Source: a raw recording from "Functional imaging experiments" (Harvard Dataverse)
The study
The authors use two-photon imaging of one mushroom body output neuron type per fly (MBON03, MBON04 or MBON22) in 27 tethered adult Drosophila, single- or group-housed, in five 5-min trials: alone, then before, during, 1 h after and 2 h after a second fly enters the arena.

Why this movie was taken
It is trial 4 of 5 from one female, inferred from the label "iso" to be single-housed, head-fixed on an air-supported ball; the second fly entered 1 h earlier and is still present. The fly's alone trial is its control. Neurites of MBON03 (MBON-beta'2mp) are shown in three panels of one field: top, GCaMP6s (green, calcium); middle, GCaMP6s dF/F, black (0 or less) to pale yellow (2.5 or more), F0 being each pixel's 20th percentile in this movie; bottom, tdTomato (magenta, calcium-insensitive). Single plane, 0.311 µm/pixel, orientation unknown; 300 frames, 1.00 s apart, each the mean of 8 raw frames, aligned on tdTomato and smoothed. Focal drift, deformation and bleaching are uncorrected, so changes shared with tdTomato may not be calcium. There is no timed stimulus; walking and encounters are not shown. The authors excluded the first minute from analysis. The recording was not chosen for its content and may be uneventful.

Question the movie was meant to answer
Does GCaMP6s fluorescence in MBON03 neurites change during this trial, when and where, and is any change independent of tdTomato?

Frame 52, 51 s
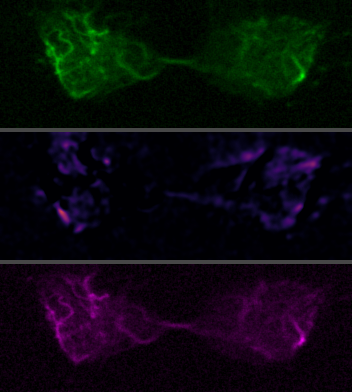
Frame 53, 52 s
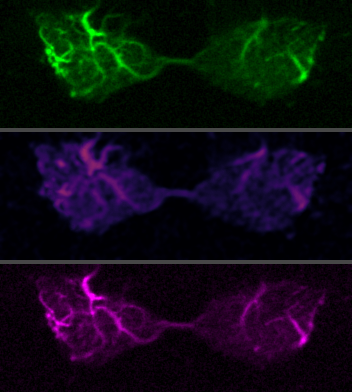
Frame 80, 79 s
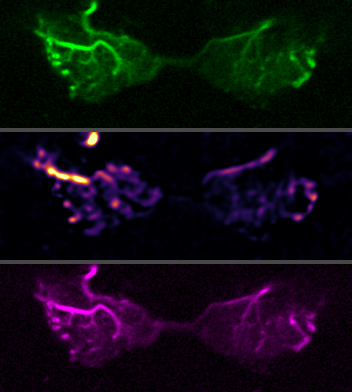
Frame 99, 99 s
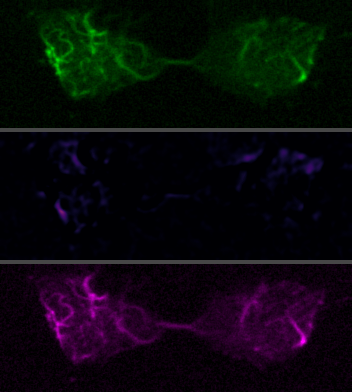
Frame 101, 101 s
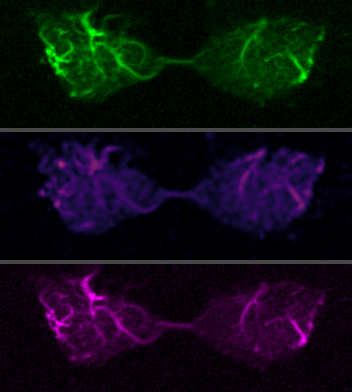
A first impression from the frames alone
MBON03 calcium rises cluster around abrupt brain movements, as if the neuron were recruited with bouts of fly activity. Frames and notes: diffuse dF/F appears in both arbors as the brain snaps back at 101, 132 and 168 s, and rises begin with shifts near 33, 177, 220, 233, 277 and 296 s. The notes count 12 of 14 large rises within 2 s of a movement, against about 41% by chance. Matched-plane comparisons (218 vs 230 s, 250 vs 259 s, 271 vs 280 s) keep a 30-50% GCaMP6s gain with similar tdTomato, so realignment is not the whole cause. Inference: a motor or arousal-related input may drive this output neuron. Mushroom body dopamine neurons are known to follow walking, so such a signal is plausible. The alone trial shows the same tendency, so nothing here makes it social.

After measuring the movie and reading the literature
Memory-centre output neuron brightens around brain jolts
In one recording of a head-fixed fruit fly, 12 of 13 calcium rises in a memory-centre output neuron fell within about two seconds of a sudden brain movement, but the same count was not significant in any of this fly's four other recordings, and what the fly was doing was not available to check.

The test that would decide the cause, alignment to walking or video, could not be run, and there is no GFP control or second fly. What follows concerns one fly.

MBON03 is spontaneously active. Its GCaMP6s:tdTomato ratio rises over seconds in both arbors together (r 0.90), and linear plane changes explain 9% of its variance. Comparing frames that show the same section, green gains 32-45% while red gains 4-6%, in 3 of 3 of the reader's pairs. These are very probably calcium signals.

In this trial 12 of 13 rises fall within two seconds of a jolt, 5.2 expected (p 0.004; local jitter p<0.001). That count alone proves little: a tdTomato-only ratio scores 11 of 13 in the same test, because jolts are themselves defined on tdTomato. Two further results carry the claim. Calcium falls do not cluster (5 of 12), whereas tdTomato signals cluster in both directions. And matched-section pairs spanning a jolt gain 0.137 log units more than pairs that do not, with steps of the same sign for both directions of shift. After nonlinear plane correction one direction is only marginal, +0.058±0.035, and a tdTomato-only ratio also steps by +0.063, so some optical contribution is likely.

It does not generalise firmly. By events 0 of 4 other trials of this fly are significant (22 of 53 pooled, p 0.056). 'During' has a same-sign step, but its matched-pair test gives p 0.085. In alone and before the step depends on the direction of shift, as focus would produce; after-2h shows none. The alone trial does not clearly show 'the same tendency'.

Jolts do not reliably evoke rises (about half of 15 bouts), and large rises occur without a large jolt at the step, in alone at about 118 s and after-2h at about 244 s, although a bigger shift precedes each by a few seconds. No order can be claimed.

Processing: averaging eight raw frames blurs jolts, and rigid alignment leaves depth change uncorrected, so both can create brief changes in dF/F at a jolt. They cannot easily create ratio gains that last many frames in matched sections, but could add to the count.

The economical reading, a bout of activity or arousal that shakes the brain and recruits the neuron, is inferred, about 50%. It fits walking-linked activity of glutamatergic neurons as a class (PMC10168698) and beta'2 dopamine neurons (PMC7873103). New would be only the extension to this identified output neuron. I found no source article; the archive holds treadmill estimates.

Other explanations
(a) Residual focus or motion artefact in the ratio, about 25% as main cause of the clustering, about 3% as cause of the transients. For: the tdTomato-only ratio passes the same count (11/13) and steps +0.063; in alone (-0.019/+0.068) and before (+0.113/-0.072) the ratio step depends on direction of plane shift; nonlinear plane prediction alone gives 9/13, p 0.025. Against, main movie: falls at chance while tdTomato falls cluster; same-sign steps; 32-45% G gains with 4-6% R in matched planes.
(b) Coincidence plus selection of the best of five trials, about 15%. For: 0 of 4 others. Against: 34/66 vs 21.8 pooled, p 0.0004, driven by the main movie.
(c) An outside sensory or social event drives both, about 10%. Untestable without encounter data; large rises also occur in alone and before, so a second fly is not required.

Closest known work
Nearest: PMC10168698 (opened in passages). Whole-brain imaging: activity rises with spontaneous walk bouts, including glutamatergic neurons as a class and mushroom-body dopamine compartments. Same: activity-locked rises. Different: walking was measured; no passage I read isolates MBON-beta'2mp.
PMC7873103 (review, passages): cites Siju 2020, beta1, beta2, beta'2 and gamma3-5 dopamine compartments active during walking. Same compartment, input rather than output neuron.
PMC6395010 (passages): brain and dopamine activity rises with walking; GFP controls show movement-artefact components.
PMC4416108 (passages): MBON-beta'2mp is one of the glutamatergic M4/6; odour and memory only in what I read.
PMC7606933 (passages): bumblebee mushroom-body extrinsic neurons vary with walking state and speed; other insect, unidentified units.
PMC8354444 (passages): model with locomotion signals in mushroom-body dopamine neurons.
Left as new: only that this identified output neuron may share the activity-linked signal, in one trial of one fly, without measured behaviour.

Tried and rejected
Raw dF/F as readout (shared with focus): replaced by ratio, plane residuals and matched pairs. The event count as sufficient evidence: rejected, since tdTomato-only signals pass it. Plane artefact as the whole cause of the transients: rejected. Nonlinear plane model: poor held-out fit in four of five movies (R2 -0.81, -0.34, 0.00, -0.11; 0.64 in after-2h), so its residual is weak evidence. Slow movement level: no relation in this movie. Fixed order of movement and calcium: not found. Alone trial showing the same tendency: not significant by events. Behaviour movie: unavailable.

